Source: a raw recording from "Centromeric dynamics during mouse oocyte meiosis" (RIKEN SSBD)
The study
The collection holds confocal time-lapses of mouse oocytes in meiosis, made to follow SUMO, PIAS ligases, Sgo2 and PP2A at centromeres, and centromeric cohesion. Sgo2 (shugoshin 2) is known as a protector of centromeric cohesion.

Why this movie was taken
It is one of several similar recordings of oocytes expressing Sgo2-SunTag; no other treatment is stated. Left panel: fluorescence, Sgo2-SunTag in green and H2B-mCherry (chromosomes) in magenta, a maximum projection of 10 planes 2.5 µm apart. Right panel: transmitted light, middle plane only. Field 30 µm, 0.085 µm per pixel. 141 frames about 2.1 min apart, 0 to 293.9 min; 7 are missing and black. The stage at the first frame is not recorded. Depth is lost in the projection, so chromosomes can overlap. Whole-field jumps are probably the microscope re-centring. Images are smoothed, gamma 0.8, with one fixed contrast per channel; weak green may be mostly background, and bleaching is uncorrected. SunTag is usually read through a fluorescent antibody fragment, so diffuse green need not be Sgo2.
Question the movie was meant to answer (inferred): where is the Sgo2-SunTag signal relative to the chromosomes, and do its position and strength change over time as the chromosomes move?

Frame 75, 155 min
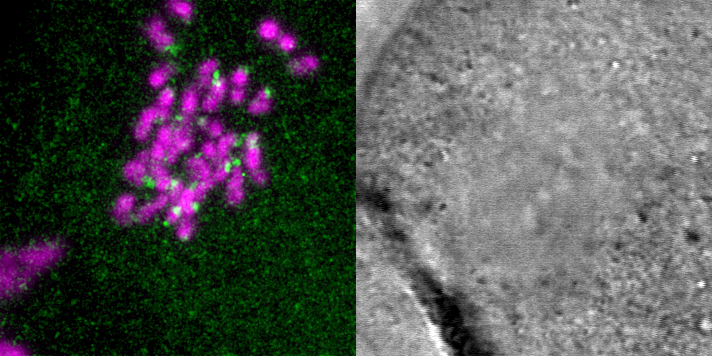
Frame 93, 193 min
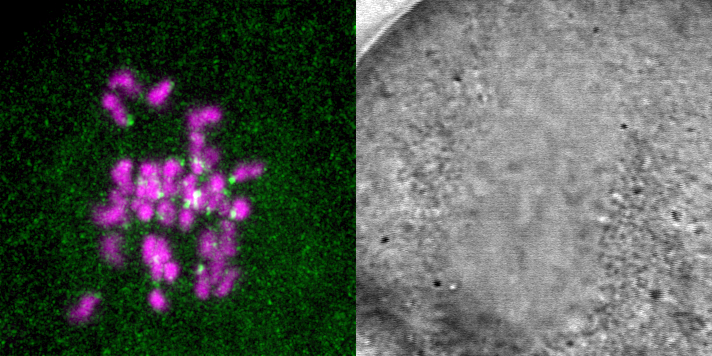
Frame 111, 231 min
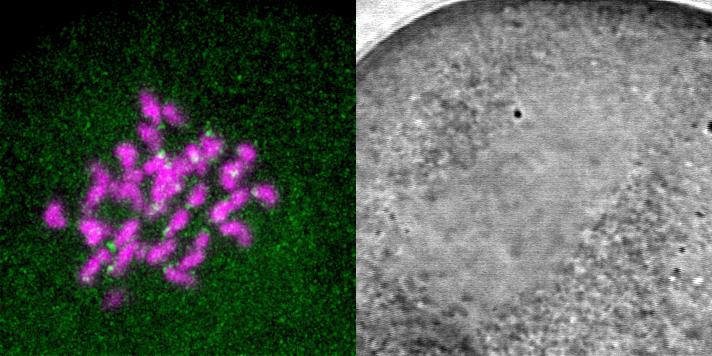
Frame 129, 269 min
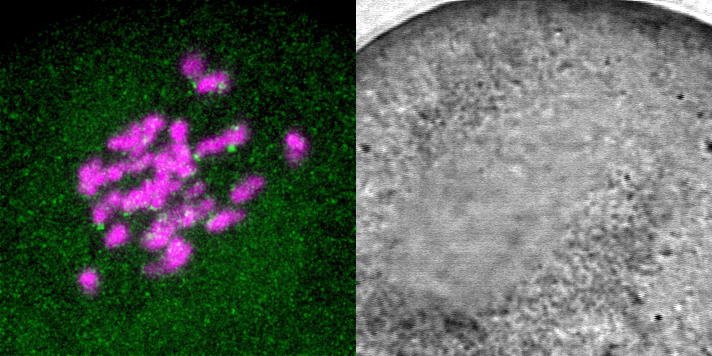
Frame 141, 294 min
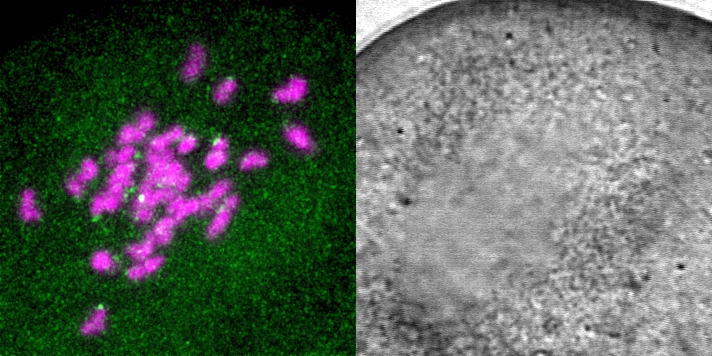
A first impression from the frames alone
Sgo2-SunTag stays on rods that appear to have lost their sister. Seen: isolated rods carry a single Sgo2-SunTag focus at one tip, as at 193, 269 and 294 min, while their H2B content resembles one chromatid. Inference: the reporter does not need a joined sister pair, or tension between sisters, to stay bound, so its presence is not evidence of protection. Established work reports that Sgo2 and PP2A at metaphase II centromeres do not confer efficient protection [PMC12436617]. A live view of Sgo2 held on separated chromatids would extend that.

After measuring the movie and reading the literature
Cohesion-protector reporter marks probably separated chromosome halves
In two of four filmed mouse eggs, chromosomes of the second division lie scattered as what are probably single, unpaired halves, and many of these carry a spot of the Sgo2 reporter that had vanished in the first division and come back, much as human eggs are already known to keep Sgo2 on single halves.

Sgo2 guards the cohesin that holds sister chromatids together at the centromere. The first reader saw single Sgo2-SunTag foci on rods that seemed to have lost their sister, and inferred that the reporter needs neither a joined sister nor tension.

First, what the movie cannot test. It has no cohesin or kinetochore marker and no depth, so sister state is inferred from DNA amount; tension and protection are not measured. The maximum projection could merge or hide rods; it cannot easily create some 41 of them, but a focus in another plane could fall on a rod by chance.

The rods are probably single chromatids. Within L22, isolated rods in the second spindle hold 2.9% of the H2B signal and isolated bivalents in the first division 7.2%. The ratio, 0.41, is near the 0.5 expected for chromatids and far from the 1.0 for dyads. About 41 rods are counted at best, against about 20 in L10. L24 scatters like L22; L10 and L11 form plates. So this concerns two of four eggs. Cause is untested; file numbering suggests two experimental arms. The L10 comparison is weakened by saturation.

The foci are real but not universal. They occur on about 88 of 144 small isolated object-frames in L22 (null 5-11%) and 71 of 90 in L24 (null 14-20%); polar-body rods in L24 are at background. Followed for three frames or more, 10 of 15 objects in L22 and 8 of 8 in L24 carry a focus at least half the time. Position is biased to the tip in most time bins, but weakly or not at all in the last. Frame 129 (269 min) is a weak example.

'Stays' is misleading. Foci fall to background at anaphase I and return as the second spindle forms, in four of four eggs. Longest track on a rod is about ten minutes, so persistence from 193 to 294 min holds for the population only. Whether sisters part before Sgo2 returns is nearly unreadable: about one rod, free of focus at frames 59-60, is the only hint.

The core claim is not new. In human oocytes centromeric SGO2 is equal on single and paired chromatids, and the authors conclude that this pool is independent of cohesion (PMC7617652). In mouse, the presence of Sgo2 and PP2A at metaphase II is already said not to show functional protection (PMC12436617). The likely source, Ding et al. 2018, could not be read; it is cited for SUMO and PIAS being needed to keep centromeric cohesin after anaphase I, so separated sisters may be its intended perturbation. What remains is a live mouse example in two eggs. A z-resolved movie with a centromere marker through frames 55-75 would settle the order.

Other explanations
(a) Isolated rods are dyads end-on or out of focus: against, ratio 0.41 to bivalents of the same egg and about 41 peaks; for, the upper tail (3.4-4.5% of H2B) includes overlaps or pairs, and size selection favours small objects. 15%.
(b) Noise or bleed-through: against, null 5-11% (L22), and polar-body rods in L24 score only about 10 of 72 object-frames, at or below their null (reporter may also be depleted there). Under 3%.
(c) Continuous retention from meiosis I: against, background counts after anaphase I; a sub-threshold residue is not excluded. 5%.
(d) Loading on joined sisters, which then part: open. The few small isolated rods at frames 59-60 are focus-free (z 4.9, probably one rod), then z 5.9-7.3 at 61-62 and 12.6 at 64, hinting that release came first, but n is too small. 30%.
(e) Overexpressed reporter binds where endogenous Sgo2 would not: not excluded; 15%.
(f) Photodamage or a sick egg as the cause of separation: not excluded; 15%; would not alter localisation.

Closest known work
Nearest: PMC7617652 (opened). Fixed human metaphase II oocytes, endogenous SGO2: 'centromeric SGO2 signal was comparable on single and paired sister chromatids (Figure 3D), indicating that association of SGO2 with centromeric cups is independent of cohesion'. Same claim; differs in species, fixed vs live, endogenous vs reporter, and ageing vs unknown cause. Left as new: only a live mouse example in two eggs.
PMC12436617 (opened): mouse; Sgo2 and PP2A at metaphase II do not confer efficient protection and 'their sole presence does not indicate that protection is indeed functional'. Covers the second half of the inference, with a functional test that this movie lacks.
PMC8013787 (opened): by title, deprotection in meiosis II does not need kinetochore tension; no Sgo2-on-chromatid result in the passages read.
PMC5612927 (opened): Mps1 inhibition gives single sisters, with Sgo2 loss proposed as the cause; reverse direction.
PMC12618256 (opened): REC8 degradation scatters chromatids live; no Sgo2 on them in the passages read.
PMC8629431, PMC3898714 (opened): no matching Sgo2 result in the passages read.
PMC1796771 (Gomez 2007): not available.

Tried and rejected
Counting rods by intensity peaks failed: dyad arms gave about 21-37 peaks in control second spindles. L11 MII objects could not calibrate dyads because polar-body material inflates the total. L10 calibration is weakened by saturation, so the bivalent-to-rod ratio inside L22 was used. L10 gave no isolated MI objects. Comparing focus height on single vs crowded rods gave no consistent difference: L22 -10 to +5%, L24 -13 to +21%. Tracking gave only short tracks (3-6 frames), so long persistence on one rod is unproven. Late fall in foci left uninterpreted.

